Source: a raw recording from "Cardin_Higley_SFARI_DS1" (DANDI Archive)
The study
MeCP2 regulates gene expression; its loss causes Rett syndrome and its excess MECP2 duplication syndrome. The authors imaged the neocortex of awake, head-fixed control, MeCP2 knock-down and MeCP2 overexpression mice to compare large-scale activity.

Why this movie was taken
It is one recording of many, not chosen for its content: female control mouse 01, no stimulus listed. Dorsal neocortex, both hemispheres from above; widefield GCaMP (470 nm excitation), brighter with pooled activity of many cells, corrected by the authors for blood flow. Left: fluorescence, fixed contrast. Right: dF/F against each pixel's clip mean, -3.4% (black) to +3.9% (white), smoothed, dim and noisy pixels damped. Midline and rear-vein changes are likely residual blood signal; mottling is noise. 200 frames, 0.3 s apart, each averaging three 10 Hz frames, 0 to 59.7 s, late in a longer session. Every 4th line used, enlarged; no motion or bleaching correction by the movie's makers. Scale not recorded; view may be rotated or mirrored. Wheel speed (2 s means): 0 until 38 s, 11-18 cm/s from 38 to 50 s, 3 at 50-52 s, then 0. Face movement (0-100 scale): 54-71 until 14 s, 25-62 from 14 to 34 s, 59-76 from 34 to 52 s, then 29-59.

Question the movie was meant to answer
How does fluorescence vary across the cortex over time, and does it change with running or face movement?

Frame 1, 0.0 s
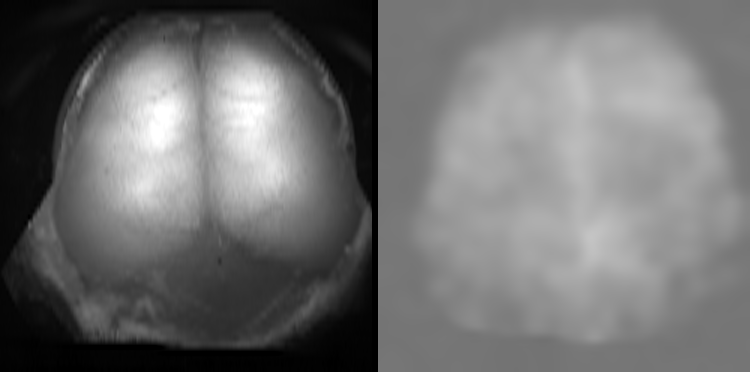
The two hemispheres of an awake mouse's neocortex lie on either side of the midline sinus, with motor areas toward the front, somatosensory areas behind and lateral to them, and visual and retrosplenial areas toward the rear. Calcium enters neurons when they spike, and GCaMP fluoresces more when it binds that calcium, so each patch pools many cell bodies, dendrites and axons. Long-range and callosal connections normally couple areas within and across hemispheres. In other mice, cholinergic and noradrenergic axons across the dorsal cortex become more active with whisking and walking (PMC10238096), so arousal and movement can shift the whole sheet. This mouse has normal MeCP2, so it offers one example of such coupling to set beside the altered groups; the clip tests whether activity follows running or facial movement.

The mouse is now standing still but its face is active, and the cortex sits modestly above its clip average, by roughly 1%, across both hemispheres. The elevation is broad, with only faint regional differences, so no single area dominates. It fits an alert, fidgeting state, although uncorrected bleaching could also raise early values. The strongest signal follows the midline and its rear end, where residual blood signal is likely, so I would not read it as retrosplenial firing. The brighter medial cortex in raw fluorescence probably reflects indicator level and optics rather than greater activity.

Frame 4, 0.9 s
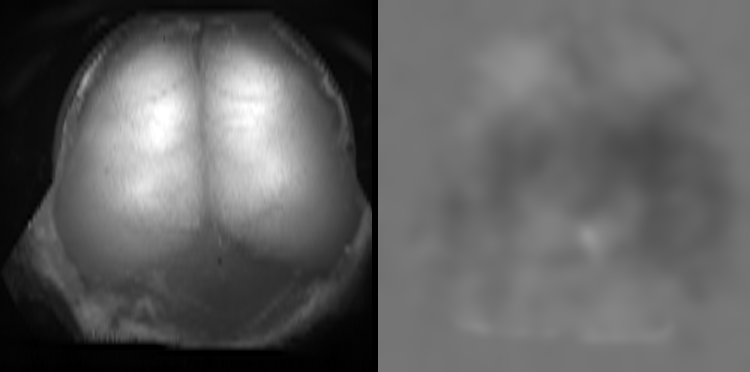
The cortex drops out of a brief shared high, and its areas do not fall together. Within a second, central and lateral territory, probably mostly somatosensory, falls from about 1% above its clip average to as much as 1% below it. Frontal, probably motor, cortex stays slightly above average in both hemispheres, though it is also fading. The decline appears on both sides, deeper on one, as expected if callosal and common thalamic or neuromodulatory inputs couple the hemispheres imperfectly.

Pooled spiking probably dropped, letting pumps and exchangers clear calcium and GCaMP unbind it; indicator decay smooths the true time course. This speed makes bleaching an unlikely cause of the initial elevation, correcting my earlier caution. The mouse remains still with an active face, so neither running nor the 2 s facial average explains the drop; a brief facial pause could be hidden. The rear-midline spot persists while nearby cortex falls, supporting a vascular origin.

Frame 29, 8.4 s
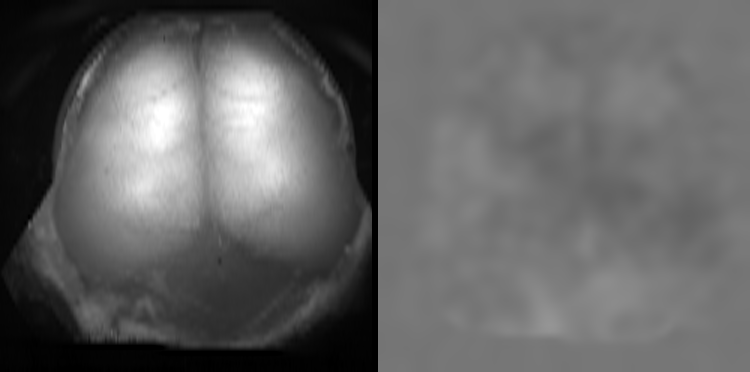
The cortex flickers between shared and regional activity while the mouse stands still with an active face. Both hemispheres rise together to about 0.6-0.9% above average at 2.1, 2.7 and 4.5 s, each time for only 0.3-0.6 s, and the rear midline swings two to four times as far. Common thalamic or neuromodulatory drive could produce such swings, but residual blood signal probably enlarges them. Frontal, probably motor, cortex stays raised while central areas sink from 3.3 s. At 4.8 s a small lateral patch, perhaps somatosensory, stays near 1% in one hemisphere after its partner has fallen, suggesting local firing that outlasts a shared rise.

Central cortex dips to more than 1% below average by 6.0 s. By 6.6 s paired patches beside the midline, probably limb somatosensory cortex, rise to nearly 1% above it, with frontal cortex at average; by 7.5 s they are again more than 1% below, and most cortex is near average at 8.4 s. Their pairing suggests limb-area spiking, perhaps from an unrecorded postural adjustment, since the wheel is still. The rear border darkens at 6.6 s, but it also darkens at 5.4 and 7.8 s while the patches are low, so that artefact alone does not make them.

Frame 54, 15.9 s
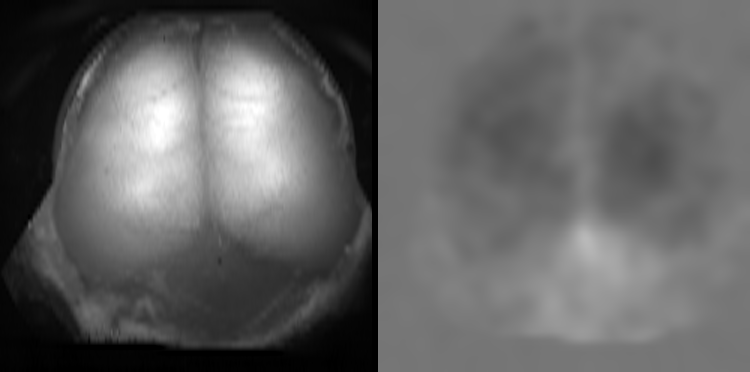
The cortex produces a brief, strong shared burst, then its central areas sink into a matched low. At 12.0 s both hemispheres rise, to about 1.5-2.5% above average in central, rear and medial cortex, probably somatosensory, visual and retrosplenial areas, but only about 0.5% toward the front. The burst is nearly gone by 12.3 s, and central territory is 1% below average by 12.6 s. Synchronous spiking followed by calcium clearance could produce this, but the fall is at least as fast as GCaMP6 half-decay in mouse visual cortex, roughly 0.1-0.5 s (PMC4177405), so blood signal or imperfect correction may sharpen it.

The low patches, probably somatosensory, sit at similar sites on both sides and hold about 0.6-1% below average from 13.8 to 15.9 s, as callosal or common thalamic coupling would predict. Facial movement eases after 14 s, so waning arousal might help sustain the low, but it began earlier, and a similar dip at 10.8-11.4 s came with an active face. The mouse never runs.

The rear-midline signal is already strong at 11.7 s, before the burst, and stays raised through 15.9 s while neighbouring cortex is low. It extends into dim tissue behind the neocortex, further evidence for a vascular contribution.

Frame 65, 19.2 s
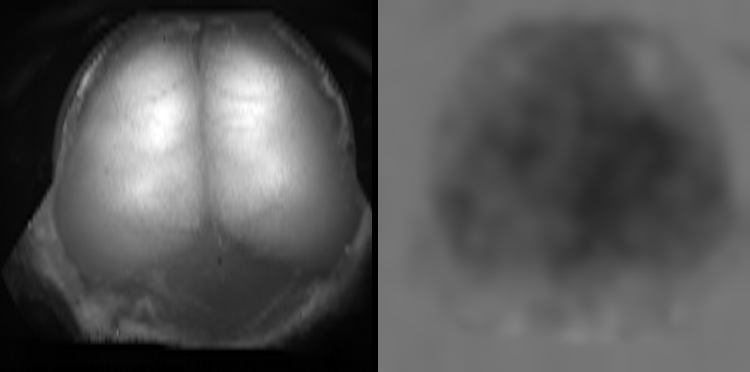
The cortex passes from a regional low into the deepest sheet-wide low so far, suggesting that pooled spiking falls across many areas together. The central low eases for one step at 16.2 s, then deepens past 1% below average by 16.8 s as frontal, lateral and rear cortex join. By 18.3-18.6 s central and medial cortex of one hemisphere is about 2% below average and its partner about 1.6%. The low stops near the rear edge of the neocortex while tissue behind falls much less, arguing against simple dimming of the excitation light.

Reduced common thalamic or neuromodulatory drive could explain this breadth. The mouse is not running, and the fall develops in the calmest facial bin so far, 16-18 s, which fits lower arousal without proving it. The rear-midline spot fades and reverses, so blood signal may deepen the medial low.

At 19.2 s a frontolateral, perhaps motor, patch is back within about 0.3% of average in the more depressed hemisphere, with only a weak counterpart opposite, while central cortex stays near 2% below. Regional activity re-emerges before the shared low ends.

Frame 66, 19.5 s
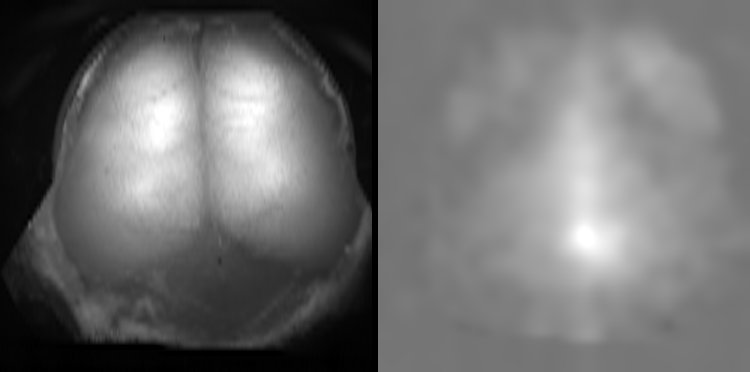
The cortex snaps up from its shared low: within 0.3 s most of both hemispheres goes from about 1-2% below average to about 0.5-1% above, and medial cortex to about 2%. Recovery this fast and broad suggests many areas resuming spiking nearly together, calcium entry being quicker than the clearance that shaped earlier declines. The frontolateral, perhaps motor, patch that had begun to recover spreads along the lateral edge at up to 1.5% above average, with weaker patches opposite, so this region probably led. Central, probably somatosensory, cortex makes a larger jump from its deeper low but reaches only about 0.7-0.9%.

Common thalamic or neuromodulatory input could release the whole sheet. In other mice, anterior lateral frontal cortex fluctuates strongly, and alike on both sides, during quiet rest (PMC10592480), which fits these patches. The mouse is not running, and the 2 s facial measure cannot show whether a brief twitch accompanied the rise.

The midline swings most, and its rear end saturates the scale at nearly 4% or more. That is quick for a blood-volume change, so I leaned too heavily on a purely vascular origin; but the brain surface does not shift sideways here, leaving imperfect blood correction, a change in depth or retrosplenial firing as options.

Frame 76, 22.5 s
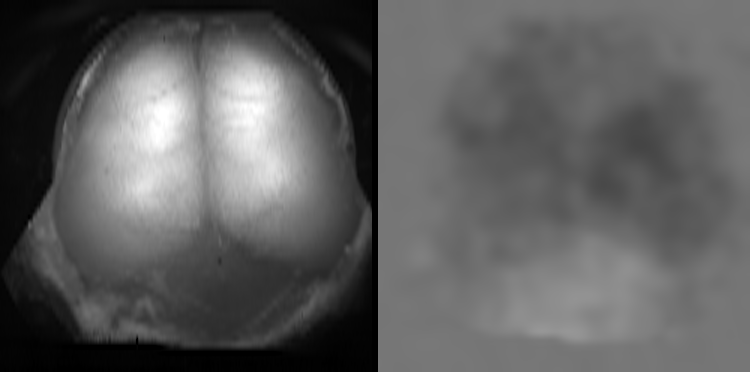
The cortex moves its shared burst inward, then loses it. At 19.8 s central, probably limb somatosensory, cortex climbs on to about 1.5-2% above average and medial cortex to about 2-2.5%, while the frontolateral patch that probably led is already fading, so the rise travels from the frontal edge toward the midline. By 20.1 s frontal and lateral cortex is near or slightly below average, while rear medial signal fades more slowly. A weaker rebound at 21.0 s leaves a compact central, perhaps somatosensory, patch of one hemisphere at average. A low then spreads, and by 22.5 s central areas are about 1% below average, again unequally.

Synchronous spiking probably alternates with reduced spiking and calcium clearance. In other work, strong, bilaterally matched fluctuations also appear at rest with minimal movement (PMC10592480). The mouse is not running, but the 20-22 s facial bin is active again, so a calm face is not needed for these swings.

Tissue behind the neocortex goes from above average to below and back between 21.0 and 22.2 s, too quickly for slow blood-volume change alone. Imperfect correction or a depth change probably contaminates the rear signal, weakening my use of that tissue as a steady reference.

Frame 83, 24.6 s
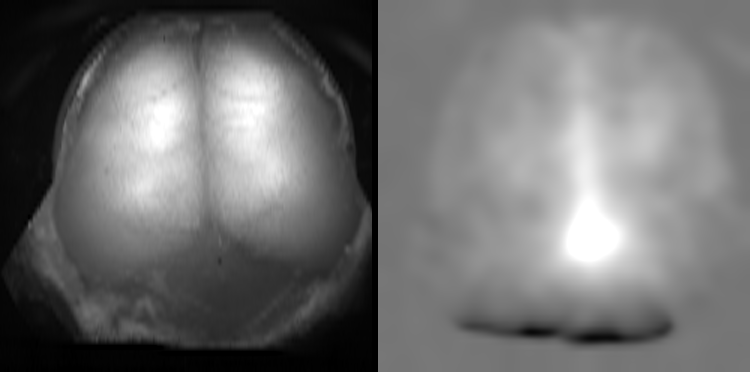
The cortex climbs out of its low in two pulses. At 22.8 s the depression is deepest, about 1.5-2% below average in central, probably somatosensory, territory of one hemisphere and about 1% in its partner. By 23.1 s a small frontolateral patch on the less depressed side is already slightly above average. Both hemispheres are close to average at 23.4 s, and at 23.7 s central cortex on both sides rises to just over 1%, with frontal and lateral cortex at average. That first pulse falls back at 24.0 s; at 24.6 s most areas reach about 1%, and central patches about 1.5-2%.

The 23.7 s pulse looks neuronal: it is regional and matched, and the rear midline stays near average. Shared thalamic input or a small limb movement could drive it. The later rise is harder to assign, because the rear midline builds from 24.0 s and saturates at 24.6 s, as it did at 19.5 s. The rear tissue border also flips from above average to nearly 3% below it within 0.3 s, but that reversal is confined to the border and the brain surface does not shift, so it is weak evidence for a postural twitch.

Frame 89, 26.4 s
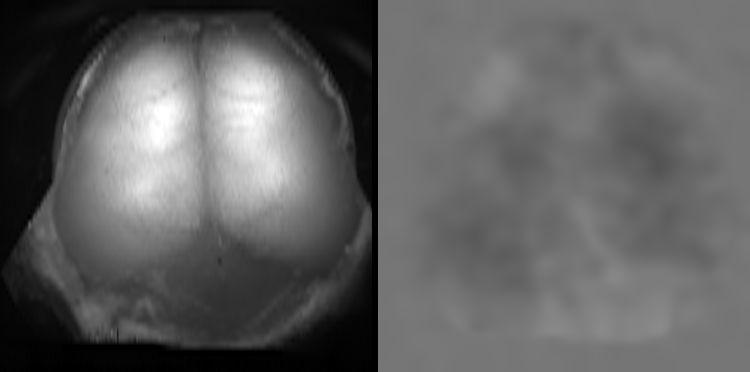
The cortex holds its shared burst, then declines region by region. At 24.9 s both hemispheres stay up, at roughly 1% in most areas and 2% in central patches. The rear border has returned to above average, so the border artefact does not set the burst; the rear midline remains saturated, so blood signal may still enlarge its medial part. At 25.8 s the border darkens even more without a midline surge, confirming that the two can separate.

Frontal and central areas, probably motor and somatosensory, fade first, slipping slightly below average on both sides by 25.5 s while rear and lateral cortex stays raised. After a partial rebound at 25.8 s, central lows return in both hemispheres by 26.4 s, slightly deeper on one side, as a frontolateral patch sits slightly above average. Reduced spiking and calcium clearance probably produce this decline, with callosal or thalamic coupling pairing the lows. The mouse is not running, and its face moves moderately during the burst and little after 26 s.

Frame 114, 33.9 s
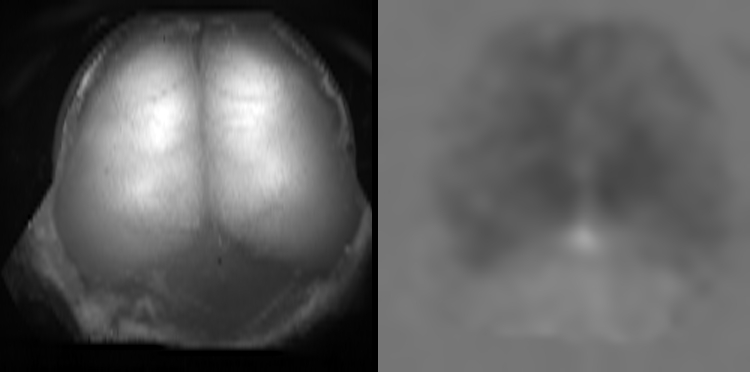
The cortex keeps cycling between shared lows and bursts. By 27.0 s nearly the whole sheet is down, by 1-1.8% in central areas, while tissue behind stays at average, making reduced spiking and calcium clearance plausible; this is also the quietest facial bin so far. By 27.6 s paired frontal, probably motor, patches stand out as medial central territory lags, as callosal or common thalamic coupling would predict. The sheet is near average at 27.9 s, then a shallower low at 28.8 s takes one hemisphere to about 1% and the other to half that. Tissue behind falls with it, so blood signal may contribute.

A slow rise follows from 29.1 s, as the face moves more in the 28-30 s bin, and most areas stand about 0.5-1% up at 30.0 s, probably through renewed spiking, although the midline surge again complicates the medial part. One central, perhaps somatosensory, patch joins this rise at 29.7 s but leaves it early, and both central patches are below average by 31.5 s. Rear cortex, probably visual and retrosplenial, lifts briefly at 32.4 s. Matched central lows of about 1% return at 33.0 s and persist to 33.9 s while the face is calm and the mouse is still.

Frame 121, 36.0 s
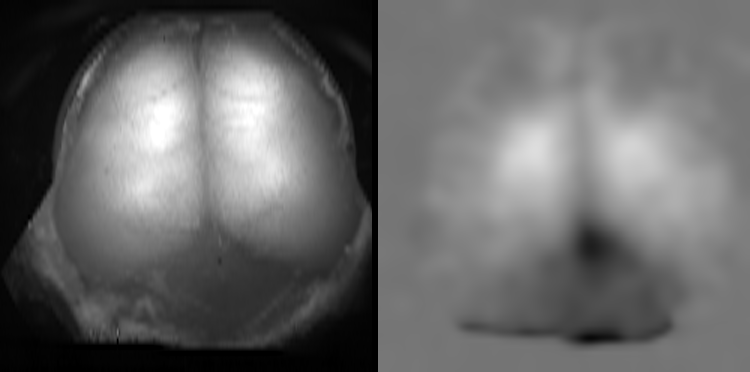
The central cortex switches from a regional low to a strong, matched burst, which begins with the mouse still off the run but its face more active. Frontal, probably motor, cortex recovers first, in one hemisphere by 34.5 s and both by 34.8 s, but slips back to average by 35.4 s while central areas stay low. Paired central patches beside the midline, probably limb somatosensory cortex, then reach about 1.5% above average at 35.7 s and 2.5-3% at 36.0 s, slightly stronger in one hemisphere, while frontal cortex stays near average.

Face movement averages higher from 34 s, so arousal, a postural adjustment or early limb movement could drive this synchronous spiking. A weaker paired burst of the same shape came at 6.6 s with no running then, so this pattern need not signal the start of a run. The rear border and rear midline darken at 36.0 s, as the border did at 6.6 s. But the patches already stand at 1.5% at 35.7 s, before the border turns, and earlier border flips came without them. The brain surface does not shift sideways, so neurons remain the better explanation.

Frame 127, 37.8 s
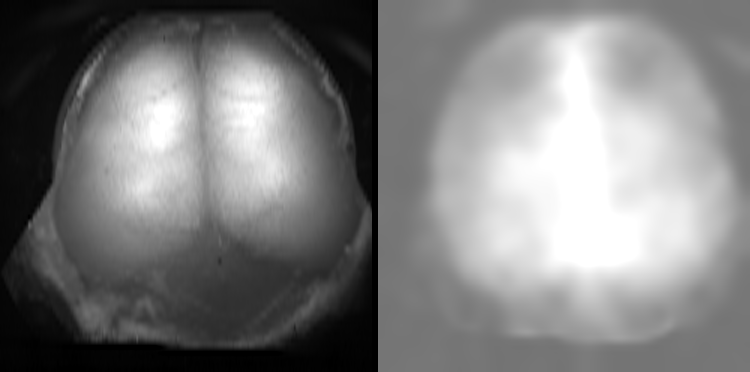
The cortex shifts its activity rearward, then enters the strongest sheet-wide rise so far, just before the 38 s bin in which running first registers. The paired central patches ease only gradually, to about 2% above average at 36.3 s and 1.3% at 36.9 s. Meanwhile rear lateral cortex, probably visual, reaches about 3% in one hemisphere and 2% in the other at 36.9 s. Its share is halved by 37.5 s, with frontal and central areas near 0.5%. In other mice, visual cortex is transiently active at locomotion onset (PMC10592480), so this may be the same response, early postural change or arousal.

At 37.8 s central, medial and rear areas jump to 3% or more within 0.3 s, while frontal and lateral cortex rises to only about 1.5-2%. Cholinergic and noradrenergic axons become active with movement and arousal in other work (PMC10238096), so such input probably recruits many areas, although 2 s speed means cannot show which came first. The midline saturates widely, so blood signal or imperfect correction probably inflates the medial part.

The rear-midline darkness lifts and returns with the flickering rear border from 36.0 to 36.6 s while the patches decline smoothly, so that artefact does not set their level.

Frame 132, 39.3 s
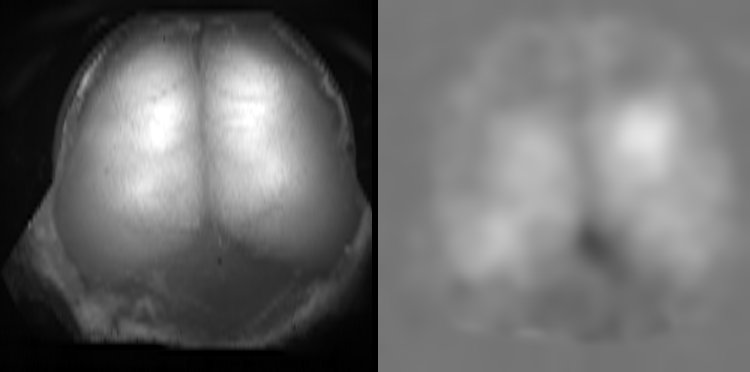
As the mouse starts to run, the cortex narrows its activity from a sheet-wide rise to paired central patches, probably limb somatosensory cortex with adjoining motor cortex. By 38.1 s both patches saturate the scale at nearly 4% or more, while frontal cortex stays near 1.5%. They remain distinct until 39.3 s, when one still stands near 3% above average and its partner has faded to about 2%. The lead now lies with the hemisphere that was slightly weaker at 36.0 s. Stepping probably drives this spiking through limb feedback and motor commands, with arousal adding a broader lift; forepaw and hindpaw sensory regions are strongly active during running in other mice (PMC10592480). Callosal coupling may help pair the patches, while uneven posture or limb use could explain the asymmetry.

Frontal and lateral cortex drops below 1% at 38.4 s, rebounds with the midline at 38.7 s, then falls again, while rear lateral, perhaps visual, cortex keeps about 1.5-2%. The patches stay above 3% through these swings, which favours neurons there. The broad rise at 37.8 s may owe more to blood signal or imperfect correction than I allowed, since sheet and midline swing together; the rear midline ends below average.

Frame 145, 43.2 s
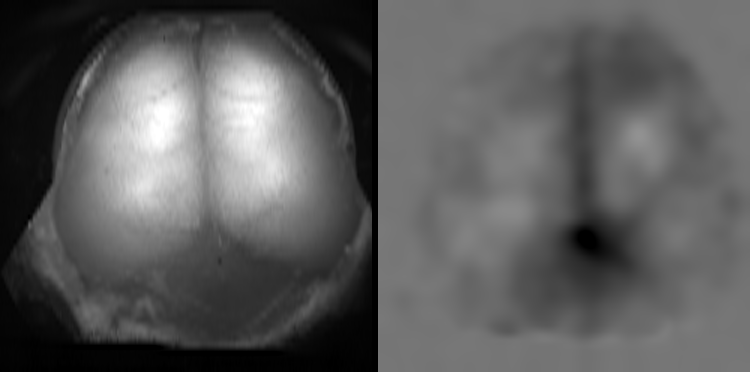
The cortex renews its paired central response as the mouse keeps running, passes through another sheet-wide burst, then lets both go without any recorded stop. The probable limb sensorimotor patches strengthen by 40.2-40.8 s, one saturating near 4% and its partner reaching about 2.5%, so the partner's fade was temporary. They become more equal at 41.4 s and dip to about 1.5% at 41.7 s as the rest of the sheet returns to average. Within 0.6 s most cortex rises again, to about 2% at 42.3 s, with the patches near 3% and the midline saturated. By 43.2 s one patch is only about 0.5-1% above average and the other barely so. Bouts of limb feedback and motor drive could pace the patches, but 2 s speed cannot separate changed gait from adaptation.

The patches stand high at 39.9 and 40.5 s while the rear midline is dark, strengthening the neuronal reading there. The sheet-wide burst is less secure, because it rises and falls with the midline, which ends more than 3% below average, probably through imperfect blood correction. Frontal cortex ends about 0.5-1% low, so running does not hold the whole sheet high, although contamination may deepen that low.

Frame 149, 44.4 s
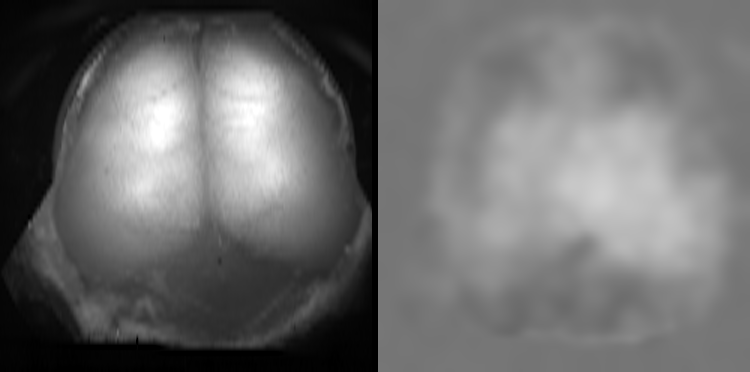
The cortex revives its paired central response, then spreads activity backward while the mouse keeps running, so the wane at 43.2 s was temporary. The probable limb sensorimotor patches gain slightly by 43.8 s, then reach about 2% and 1-1.5% above average at 44.1 s. By 44.4 s the raised area takes in medial cortex, peaking near 2.5%, and rear lateral, probably visual, cortex, at about 2% in one hemisphere and less in its partner.

Limb feedback and motor drive probably renew the patches; visual, corticocortical or arousal input could then recruit the rear areas. The patches begin to grow before the midline darkness clears at 44.1 s, favouring neurons, but clearing contamination probably adds to the jump, and the medial peak lies too near the midline to assign firmly to retrosplenial firing.

Paired frontal patches stay near or slightly below average after that darkness lifts, so contamination alone is a less convincing explanation for their low during running.

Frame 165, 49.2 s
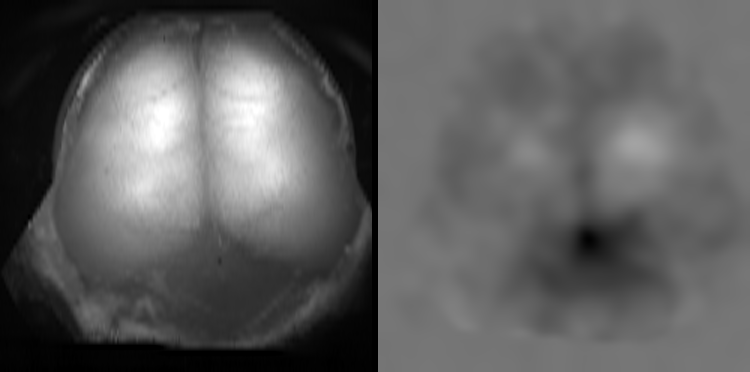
The cortex produces another sheet-wide burst during the run, then falls back to its paired limb patches. By 45.3 s the patches already stand out again. At 45.6 s they jump to about 3.5-4% and most areas to 1.5-2%, with frontal, probably motor, cortex joining at about 1-1.5%, so its low at 44.4 s was not fixed. The burst eases slightly at 45.9 s and is gone by 46.2 s, when most of the sheet is at average. Arousal input or limb feedback could have triggered it. The midline over somatosensory cortex rises with it to about 3.5%, then the rear midline plunges below -3%, so blood signal or imperfect correction probably exaggerates both the rise and its abrupt end.

The patches do not vanish with the sheet: they stay near 1.2-1.6% at 46.2-46.5 s, then regrow to about 2.5% and 1.6% by 47.7 s before waning to about 1% and 0.3% at 49.2 s, the same hemisphere leading. Persistence and regrowth suggest continuing limb drive rather than lingering calcium. The rear midline swings from 2.5% above average at 47.1 s to about 3% below at 48.3 and 49.2 s, too quickly for slow blood-volume change alone, and may deepen the neighbouring medial low.

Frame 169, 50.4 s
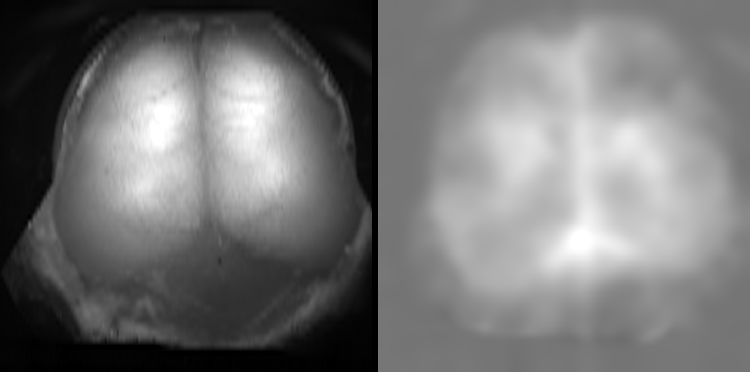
The cortex renews its limb and rear lateral activity late in the run, then jumps together as wheel speed falls in the 50-52 s bin. The paired limb sensorimotor patches strengthen to about 2% and 1% above average by 49.5 s. Rear lateral, probably visual, cortex joins by 49.8 s, more strongly in one hemisphere, perhaps through visual or corticocortical input; both responses weaken by 50.1 s.

By 50.4 s most areas leap to about 1-3%, including lateral cortex far from the midline, while frontal, probably motor, cortex rises least. Both limb patches reach about 3%, nearly equal. Braking, a postural change or an arousal pulse could synchronise spiking across areas, although 2 s speed cannot time the stop against this jump.

The same jump saturates the midline sinus and its rear branches, reversing their darkness within 0.3 s. That is too fast for slow blood-volume change alone, and the brain surface does not shift sideways, so imperfect correction or a change in depth probably inflates the burst.

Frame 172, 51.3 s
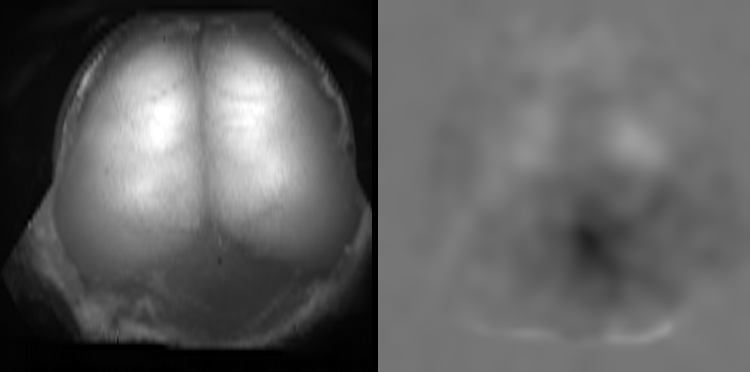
The cortex sustains its sheet-wide burst as the wheel slows, then loses it abruptly while its limb areas keep a remnant. At 50.7 s most areas stay about 1-3% above average and one probable limb sensorimotor patch reaches about 3.5%. The lead has switched to the hemisphere that trailed through the run, whose frontal cortex is also the higher. Synchronous spiking, perhaps from braking, postural feedback or arousal, probably supports much of this burst, because such a one-sided lead is hard to explain by signal from a midline vessel. The midline stays near 2.5-3.5%, however, so contamination still inflates the medial part.

The burst eases by 51.0 s, and by 51.3 s most cortex is near or below average. Reduced spiking and calcium clearance probably contribute, but the rear midline flips from saturation to more than 2% below average within the same 0.3 s, so imperfect correction probably sharpens the collapse and deepens the rear medial low.

The limb patches survive at roughly 1% and 0.6%, and the lead is back with the hemisphere that was stronger through most of the run. Uneven limb feedback during stopping could explain this brief reversal, although callosal coupling still pairs the patches.

